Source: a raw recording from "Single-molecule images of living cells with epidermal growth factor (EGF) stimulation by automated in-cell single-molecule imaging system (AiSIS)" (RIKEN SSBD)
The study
An automated microscope finds, focuses and films serum-starved CHO-K1 (Chinese hamster ovary) cells expressing human EGFR-GFP, while a robot adds EGF or mock solution. The collection is one short movie per well from the inner 60 wells of a 96-well plate, imaged in sequence on one day; 33 wells are available here.

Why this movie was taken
It is the field from well D5 (well inferred from the file name). Grey is EGFR-GFP in the basal plasma membrane, by TIRF with 488 nm light. A spot can be one receptor, a cluster or unresolved neighbours. The well's EGF dose (or mock) and time since addition are unknown; 'AD' in the file name may mean after addition, and no addition is recorded during the movie. Single panel, 512 x 512 pixels, 0.072 µm per pixel (37 µm across); 100 consecutive frames, 33 ms apart, 0 to 3.3 s. Scaled to 8 bits (brightest spots may be clipped; brightness not comparable between movies), lightly smoothed, fixed contrast, no time binning or photobleaching correction. Not chosen for what it shows; it may be uneventful.

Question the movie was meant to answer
How are EGFR-GFP spots distributed on the basal membrane, and how do their positions, brightness and number behave over 3.3 s?

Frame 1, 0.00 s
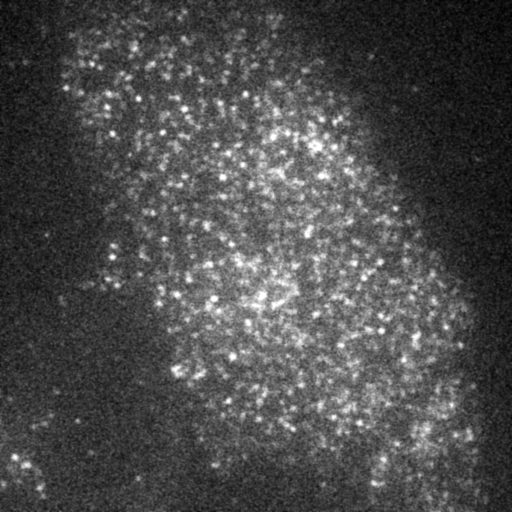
A CHO-K1 cell presses its basal membrane against the glass, displaying human EGFR-GFP, a single-pass receptor tyrosine kinase. CHO cells are known to have little or no EGFR of their own, so the labelled receptors probably make up most of the signalling pool. In other work, unliganded EGFR diffuses as monomers and some preformed dimers; EGF favours dimers and larger clusters whose phosphorylated tails recruit Grb2 and Shc, slows the receptors, and sends many into clathrin-coated pits. The movie asks how the receptors are spread and how they move, brighten or vanish within 3.3 s.

At this moment the receptors cover the whole adherent footprint as hundreds of discrete spots above a diffuse haze, which probably combines fast or unresolved receptors with some fluorescence from deeper in the cell. Spot brightness varies widely: many are faint, while scattered bright ones suggest several receptors together, in clusters, pits or chance overlap. Receptors also concentrate in irregular patches near one cell margin and in a streaky patch in the central footprint, perhaps where membrane is folded, lies closer to the glass, or overlies endosomes. Part of a neighbouring cell carries a few more spots. One frame cannot reveal mobility or whether EGF is bound.

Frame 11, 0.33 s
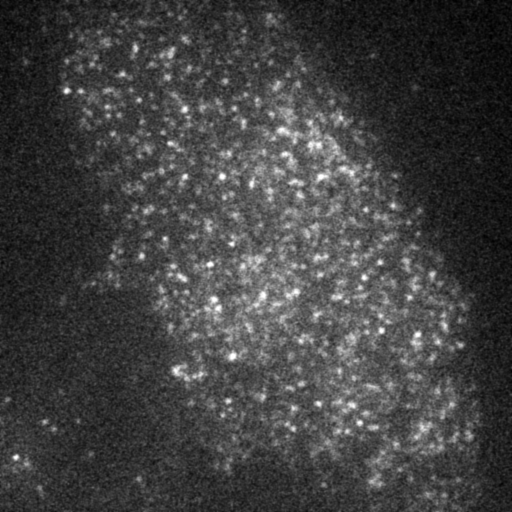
The receptors are sorting into two mobility classes, and brightness goes with the class. About two-thirds of the hundred brightest spots hold position to within roughly 0.17 µm for the whole third of a second, as does the curved cluster at the cell margin. These are probably receptors confined in clathrin-coated pits or clusters, or tethered to the cortex. Among the faintest spots only about one in seven does so, although some of that loss is failed detection rather than movement. At the roughly 0.1–0.4 µm²/s reported for EGFR-GFP in CHO cells (PMC6650801), a receptor would wander about 0.4–0.7 µm, enough to lose its identity in so crowded a membrane.

The haze and central patch have dimmed, and several bright spots have faded. GFP bleaching is the likeliest main cause, since net internalisation should be slight in 0.33 s. The central patch also changes its streaks within tens of milliseconds and breaks into separate spots, which argues against a rigid membrane fold; moving receptors or shifting membrane and vesicles just above it fit better. Immobile spots alone do not show that EGF is bound.

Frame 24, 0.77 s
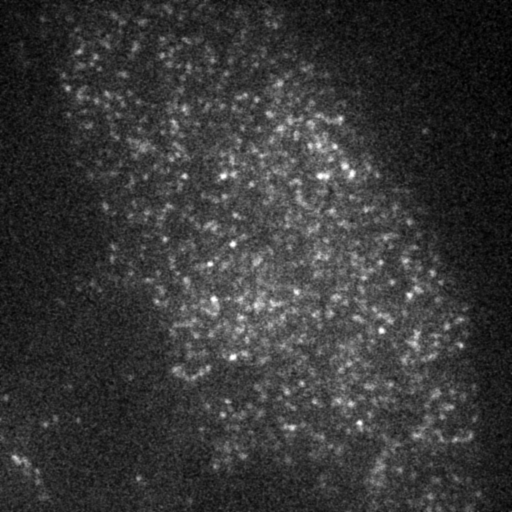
The immobile receptor population is now clearer, because the mobile background and haze keep dimming while about two-thirds of the hundred brightest spots hold position to within a spot width for another 0.44 s. That persistence strengthens the case for confinement, though pits, cortical tethers and stable clusters remain indistinguishable here. Bleaching probably still drives the overall loss.

One pair in the lower central footprint shows how individual sites fade: both members persist to 0.53 s, then one is largely lost by 0.63 s while its neighbour stays. So sharp a loss fits bleaching of one or a few GFPs, or receptor escape, better than gradual internalisation.

In the patch near the cell margin, a few compact spots stand out by 0.63–0.77 s as the surrounding cluster thins, perhaps through receptor encounters or trapping. The curved marginal cluster persists but dims. Receptors also line up along the lower margin and in the neighbouring cell, perhaps on membrane folds or edges. Nothing here reports EGF binding.

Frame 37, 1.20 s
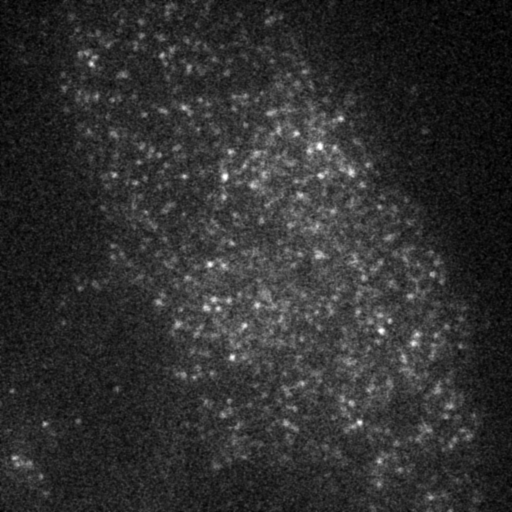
The receptor population keeps exchanging while its most confined sites endure. Most of the brightest spots still occupy the same places after another 0.43 s, although individual sites gain or lose signal. One long-lived spot in the central footprint halves at about 0.90 s, recovers by 0.97 s, drops again to about 40% by 1.13 s and partly returns by 1.20 s, while its neighbour stays. Such reversals fit GFP blinking or receptor exchange better than bleaching alone.

Confinement sites also gain signal. In the patch near the cell margin, a compact spot stands out from about 0.90 s and holds to 1.20 s as spots nearby fade. In the lower central footprint one fixed spot gains two or three close neighbours while itself weakening from about 1.10 s. Mobile receptors are probably arriving and pausing there, since bleaching cannot add signal, though crowding allows chance overlap.

The curved marginal cluster now appears as a row of separate faint spots along the same line, so its receptors probably still share one lasting structure, perhaps a membrane edge, even as individual members come and go.

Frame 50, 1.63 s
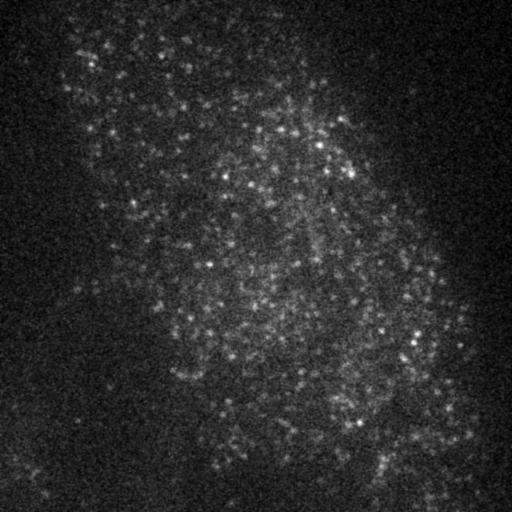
The confined and mobile receptor pools behave as before, but individual sites now say more about their make-up. A bright spot near the margin, one in the central footprint and a close pair farther along the cell hold position throughout. Another fixed spot, bright at 1.20–1.27 s, weakens by 1.33 s, dips to about half at 1.47–1.50 s, then partly recovers in place by 1.63 s. Partial loss without displacement suggests that site held several GFP-tagged receptors, while the recovery points to blinking or exchange as well as bleaching.

A confined site is also lost. In the lower central footprint, the spot that had stayed in place since 0.00 s falls to background by about 1.27 s, as two or more of the neighbours gathered around it disperse or fade by about 1.33 s; one neighbour lingers. Bleaching or escape of the site's last receptors would fit, and the brief gathering did not outlive it. Near the margin, by contrast, a persistent spot acquires a close neighbour from about 1.40–1.50 s, and signal remains concentrated there at 1.63 s. Mobile receptors probably joined or paused beside it, but dimerisation, pit recruitment and simple proximity cannot be distinguished.

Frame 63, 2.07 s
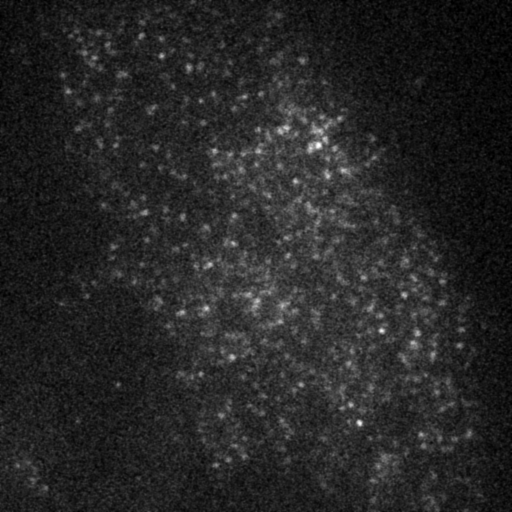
The receptors near the cell margin are gathering more tightly around a confined site, while elsewhere the population keeps dimming. The long-lived bright spot there stays put but weakens by about a third around 1.90–2.03 s; it acquires a close neighbour from about 1.70 s, stands beside a second one at 1.93 s, and by 2.00–2.07 s sits in a small branching group. Mobile receptors are probably pausing beside it, and local membrane shape may help concentrate them. A close bright group farther along the same margin loosens from 1.70 s, so not every such encounter lasts.

Confined sites also fluctuate. The bright central spot weakens sharply at 1.77 s, then partly recovers in place by 1.93 s. This suggests GFP blinking or receptor exchange rather than bleaching alone. Two fixed spots farther along the cell hold throughout.

The curved marginal cluster is again outlined as an arc at 1.63–1.70 s before fragmenting along the same line, which supports a lasting membrane edge that receptors visit.

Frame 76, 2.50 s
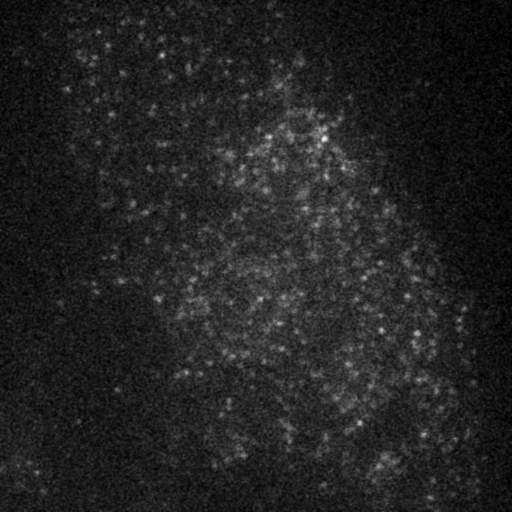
The receptors near the cell margin divide between two neighbouring fixed sites within their patch. The bright site weakens by 2.13 s, then partly recovers, and from about 2.20 to 2.47 s it forms a close pair with a second site roughly 0.6 µm away. By 2.50 s the first has faded to about half and the second is the brightest. Because both were lit at once and neither moved, signal shifted between two sites rather than one cluster travelling; receptors may have exchanged, or GFPs at the first may have bleached or blinked. Local membrane shape probably keeps this patch enriched.

A site at the opposite edge brightens at 2.13 s, stays there to about 2.43 s, then fades: probably receptors pausing for some 0.3 s, too brief for a typical pit to mature and internalise.

Elsewhere confinement persists. The brightest fixed spot in the lower footprint stays put but is clearly dimmer by 2.47–2.50 s, which could be blinking, exchange or loss of some fluorescent GFPs. The looser central groups disperse within about 0.1–0.2 s.

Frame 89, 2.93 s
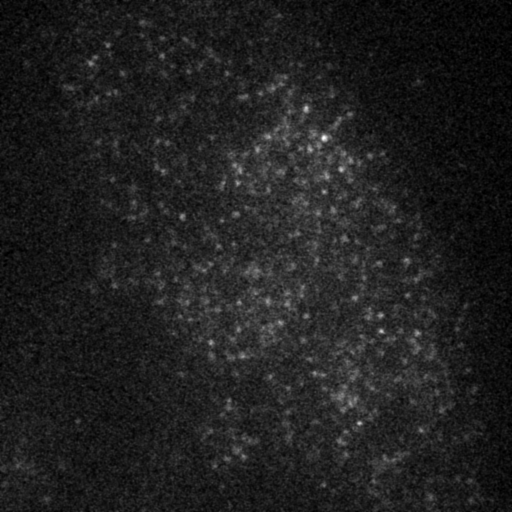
The receptors at the margin-patch site that was brightest at 2.50 s stay confined: the spot, lit since about 2.20 s, holds position to within about a spot width for the full 0.43 s, gains signal and remains the brightest at 2.93 s. Its older neighbour stays weak. A pit, stable cluster or cortical tether would each fit. Farther along this margin, another site brightens at 2.57–2.63 s, weakens, then returns in nearly the same place by 2.80 s and again at 2.93 s, suggesting repeated receptor visits or GFP blinking.

The fixed spot in the lower footprint that had just dimmed brightens at 2.57 s, weakens by 2.73 s and is still detectable at 2.93 s, so its fluctuations are not bleaching alone. Receptors nearby form a loose group from 2.80 s that lasts to 2.93 s, too briefly to separate trapping from chance crowding. Many fainter spots away from these sites continue to dim, probably through bleaching. None of this reports whether EGF is bound.

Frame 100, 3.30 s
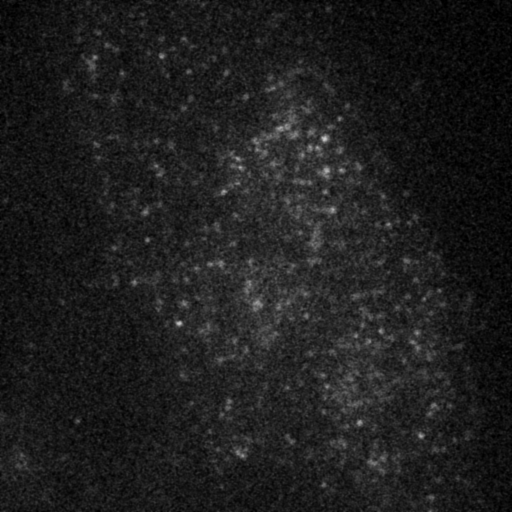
Receptors keep returning to confined sites up to the end of the movie. In the margin patch, the brightest site holds position for another 0.37 s, about 1.1 s in all. Its neighbour roughly 0.6 µm away, which was the bright site at 1.63 s and had faded almost completely by 3.03 s, lights up again in the same place, peaking at 3.17 s and weakening by 3.30 s. Receptors probably revisited a standing trap there, though GFP recovery would look the same.

At the edge of the lower central footprint, a new compact spot appears by about 3.17 s and brightens in place through 3.30 s. Bleaching cannot add signal, so receptors probably arrived and became confined, though GFP recovery or vesicle delivery could look the same. A site nearer the centre brightens for only about 0.15–0.2 s before fading. Between these areas, an elongated patch emerges from 3.00 s and persists, where a fainter streak stood at about 1.4–1.65 s: perhaps a membrane ridge or a receptor-carrying compartment just above.

Overall, the movie supports confined sites amid rapidly exchanging receptors, with probable bleaching. It cannot distinguish EGF from mock treatment.

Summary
The adherent CHO-K1 cell displays EGFR-GFP across its basal membrane. Most receptors probably diffuse and meet only briefly, while others stay confined, whether in clathrin-coated pits, clusters or cortical tethers. At 0.00 s nearly 500 spots stood above a haze. Over the first 0.33 s about two-thirds of the hundred brightest held position, but only about one in seven of the faintest. Roughly 45 of the first frame's sites carry a spot in at least four-fifths of all frames, including two in the lower footprint. Other fixed sites lost, recovered or gained signal, consistent with bleaching, blinking and receptor exchange. Near one margin, two fixed sites about 0.6 µm apart took turns: one was bright around 1.63 s, faded by 2.50 s and lit again at 3.17 s; the other held from about 2.20 to 3.30 s. A curved marginal cluster kept one line, as an arc or a row of spots, to about 2.7 s before fading. Haze and spot brightness fell throughout, probably mainly by bleaching. No internalisation event was identifiable, and nothing reports EGF binding.

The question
The movie answers this partly. Distribution is clear: receptors span the footprint unevenly, with a lasting enriched patch near one margin (0.00 to 3.30 s). Position is clear for the fixed spots: about 35% of all detectable spots stayed within 0.17 µm over the first 0.33 s, against about 5% expected for a single match by chance. That is a fraction of spots, not receptors, because the haze is not counted, and I have no diffusion coefficient for the mobile pool. Spots vary in brightness and some recover in place (1.77 to 1.93 s), but receptor number per spot is unknown, and the brightest are clipped early on. Cell signal falls to about 37% by 3.30 s. Spots above a fixed brightness become far fewer, whereas those standing out from the local fluctuations fall only from about 490 to 420 (some of these will be noise), so sites dim more than they vanish. Off-cell background also darkens, to about 47%, so not all the dimming is receptor loss. EGF and mock treatment cannot be distinguished.

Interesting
1. The margin patch keeps about 41% of its signal, while the membrane toward the opposite edge keeps about 33%. Receptors may be trapped or resupplied there, or the membrane may simply sit closer to the glass. The modest difference is fairly sure, the cause is not. A membrane dye beside EGFR would test geometry; bleaching the patch alone would test resupply.

2. Receptors form arcs and rows. Some are brief, such as the patch's ring at 2.50 s and rows at 3.30 s; the curved line at the margin lasts more than 2 s while its spots change. They may follow ruffles, adhesion borders or actin; chance alignment is possible for the brief ones. Confidence is low. Imaging actin and paxillin, then disrupting actin, would test it.

3. A faint spot in the gap between the cells stays put from first frame to last, while another close by wanders over about 1.5 µm between roughly 0.9 and 2.6 s. The wanderer suggests that some membrane may cross the gap; the fixed one could be a receptor in it, a remnant or a particle on the glass, so some "confined receptors" may be glass-bound. The contrast in behaviour is fairly sure, the identities unknown. Untransfected cells, bare glass and clathrin co-imaging would help.

